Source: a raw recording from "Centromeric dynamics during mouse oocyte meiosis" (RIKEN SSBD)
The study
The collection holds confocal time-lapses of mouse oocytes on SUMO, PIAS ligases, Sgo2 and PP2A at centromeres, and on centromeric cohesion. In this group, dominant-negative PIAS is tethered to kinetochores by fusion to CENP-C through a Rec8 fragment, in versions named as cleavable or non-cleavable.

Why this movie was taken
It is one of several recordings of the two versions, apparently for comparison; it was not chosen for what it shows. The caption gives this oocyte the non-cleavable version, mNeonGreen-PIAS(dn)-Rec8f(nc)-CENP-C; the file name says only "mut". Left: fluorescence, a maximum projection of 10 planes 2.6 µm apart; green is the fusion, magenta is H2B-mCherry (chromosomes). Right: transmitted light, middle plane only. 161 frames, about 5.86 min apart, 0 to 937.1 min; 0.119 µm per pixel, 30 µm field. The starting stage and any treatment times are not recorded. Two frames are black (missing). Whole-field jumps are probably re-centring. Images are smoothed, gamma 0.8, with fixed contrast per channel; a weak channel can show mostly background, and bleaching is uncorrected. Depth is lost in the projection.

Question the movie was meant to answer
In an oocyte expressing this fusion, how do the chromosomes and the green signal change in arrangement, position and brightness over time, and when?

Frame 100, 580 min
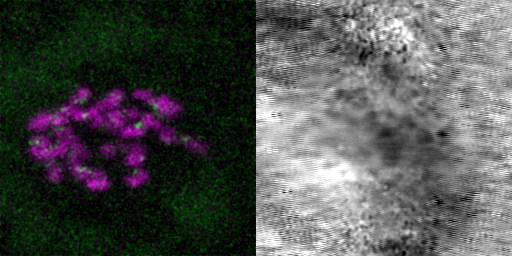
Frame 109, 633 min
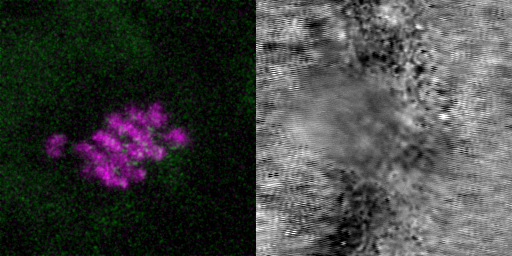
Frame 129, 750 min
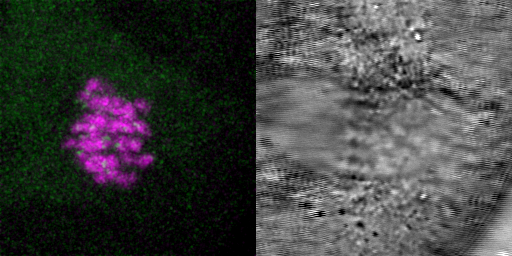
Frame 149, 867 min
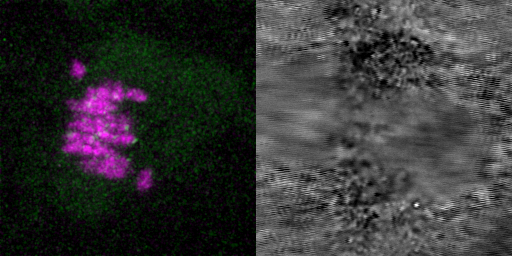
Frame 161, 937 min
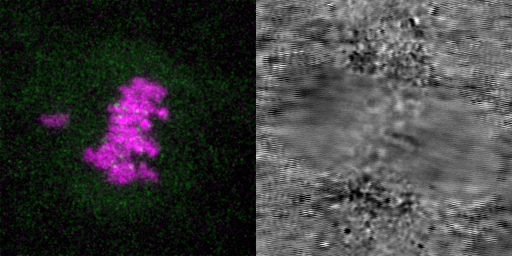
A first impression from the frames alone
Single chromosomes repeatedly leave the late band, twice toward opposite poles at once. Seen: small H2B bodies stand several micrometres from the band in many frames from 779 min. Some return by 873-879 min, and at 908 and 931 min two lie off opposite faces together. No clear fusion focus is visible on the lasting outliers. Established: metaphase II chromosomes normally stay near the equator. Inference: weak attachment and recapture, loss of sister cohesion, or poor kinetochore function on particular chromosomes. Opposite displacement is what two separated sisters might do, but the outliers' H2B, about 4% of the set each, does not separate a chromatid from a pair. Notes found such outliers rare or absent in other oocytes of the group, so the fusion alone does not explain them.

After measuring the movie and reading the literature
Stray chromosomes leave a late metaphase-II plate
Late in this one mouse egg's second division, two or three small chromosome bodies repeatedly stand clear of the main plate, sometimes on opposite sides; this resembles what is already known to happen when the links between sister chromatids weaken, but here neither the cause nor whether the bodies are single chromatids could be tested.

The test that would decide the cause, counting kinetochores or DNA per body in 3D, cannot be run on these projections. What follows separates what is seen from what is guessed.

Seen, in one oocyte: it divides at frame 84, scatters its chromosomes at 100-105 and forms a meiosis II band from about 109. Small H2B bodies then stand at least 1 µm from the band in 25 of 50 readable frames of 112-161 and 22 of the last 36 (19-23 by threshold). From 137 to 149 two lie near opposite corners of the band; at 152-153 none is separate; at 156 and 160 two lie off opposite faces, up to about 12 µm from the band's centre. Return is likely but not tracked. One outlier carries a fusion focus in 6 frames, contrary to the first reader; the far bodies show none clearly. Projection cannot invent a separate body, but it hides depth.

Seen elsewhere: in matched late windows the other five oocytes have at most 1 outlier frame each at the standard threshold. The reader was right that they are rare. Only L24 and L37 are mostly edge-on there, so the three face-on oocytes could hide poleward movement. Non-cleavable L24 has an earlier run, 112-125, of two small bodies leaving together. Thus sustained straying occurs in 2 of 4 non-cleavable and 0 of 2 cleavable oocytes, late straying in only 1 of 4: too few to tie it to the fusion.

Untested, cause: I favour partial early loss of sister cohesion (about 50%). One body here and two in L24 are small, L25 shows more bodies than L36 in every segmentation, and bands are wider in L13 and L24 than in cleavable L37. Against this, small dyads elsewhere reach the same shares (2.5-2.6% at the 10th percentile), the lower-right body reaches 5.1%, L24's 19-23 bodies fit 20 dyads, and L7 is orderly. Poorly attached whole dyads are nearly as likely (about 38%); cleavable L37 shows brief, nearly detached bodies too. A polar-body chromosome seen in projection is not excluded for the far bodies.

This is close to expected. Ding et al. 2018, very probably the source and not readable here, is credited with showing that SUMO and PIAS keep pericentromeric cohesin after anaphase I. The nearest paper I opened shows chromatids dispersing in live eggs with reduced Rec8, about 62% of misaligned ones returning; a REC8 degron does likewise. What is left as new is one oocyte with a PIAS fusion behaving in a similar way.

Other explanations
1. Intact dyads with poor attachment or unfinished congression (about 38%). For: the lower-right body (up to 5.1%, 4.5 µm2) fits a dyad; shares overlap small dyads of other oocytes; the band was irregular through 613-750 min; cleavable L37 has an outlier at frame 100 and brief nearly detached bodies at 143 and 156. Against: excursions grow at 156-161, about 5 h after the band formed, while L37, edge-on, has 0 of 36 late frames with a body beyond 1 µm. Not tested: tubulin, attachment.
2. Polar-body or cytoplasmic chromosomes passing in projection (about 9%). For: depth is lost, bodies dim and reappear, and polar-body chromosomes enter other fields. Against: nearer bodies emerge beside the band and move with it; far bodies lie in or at the edge of the granule-poor zones beside it (middle plane only). The far bodies of 156-161 are not excluded.
3. Photodamage or decline of this oocyte (about 3%). For: 15 h of imaging, one oocyte. Against: companions imaged equally long keep compact sets.
Noise, saturation, splice: excluded by persistence, threshold checks and at most 2% saturated band pixels.
Projection: it cannot create a separate body, but can make a chromosome displaced in depth look off the band, shrink true gaps and inflate outlier shares.

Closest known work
Nearest opened: PMC9858517, live metaphase II mouse eggs with partly degraded Rec8. Sisters split, some chromatids disperse, about 62% of misaligned chromatids return to the equator within 3 h, and separated chromatids are often repositioned on opposite sides. Same: small H2B bodies off the equator, some apparently rejoining, at times opposed. Different: direct Rec8 degradation, 3D tracking, chromatid identity established. Left as new here: only that similar straying is seen in one oocyte with a PIAS(dn) fusion.
PMC12618256 (opened): REC8 degron gives up to four single chromatids and scattering in metaphase II, also when REC8 is removed in meiosis I.
PMC12436617 (opened): single chromatids when separase stays active between the divisions; cites Ding et al. 2018 on SUMO/PIAS.
PMC8629431 (opened): removal of centromeric REC8 gives single chromatids after meiosis I; returned passages contain no SUMO discussion.
PMC9656630 (opened): review, no match for SUMO or PIAS.
PMC3149067 (not opened; abstract): cohesion loss and scattering in long mitotic metaphase arrest.
PMC11442388 (not opened): Aurora B/C and alignment in meiosis II, relevant to the attachment rival.
Ding et al. 2018 (not available): probable source.

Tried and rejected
My earlier claim that outliers follow the non-cleavable version (3 of 4 against 0 of 2): withdrawn after matched windows. L25's outliers are isolated frames (at least 1 µm in 1 of 34 late frames; 7 of 34 at the high threshold), matching the single early frame 118 of cleavable L36. At the high threshold L36 scores 19 of 36 late frames with 3 opposed; I attribute this to its spread set breaking into pieces, but it shows that the measure is threshold-sensitive in face-on sets.
H2B share as chromatid test: not decisive; mouse chromosomes vary about threefold in length, overlap biases shares, and shares within one L24 plate run 1.3-10.7%. Absolute H2B: projected total rises from about 26 to 35-42 units, unusable over time. Watershed counts in edge-on bands (13-27 in L13; medians 8-16 in L37 by setting): unusable. Most gaps in L25 108-120, L7 104-110 and L36 104-110 are polar-body chromatin or loosely spread sets and were set aside after viewing. Spindle axis is inferred from the band and transmitted light, without tubulin. L44 and L28 were not opened (limit of five).

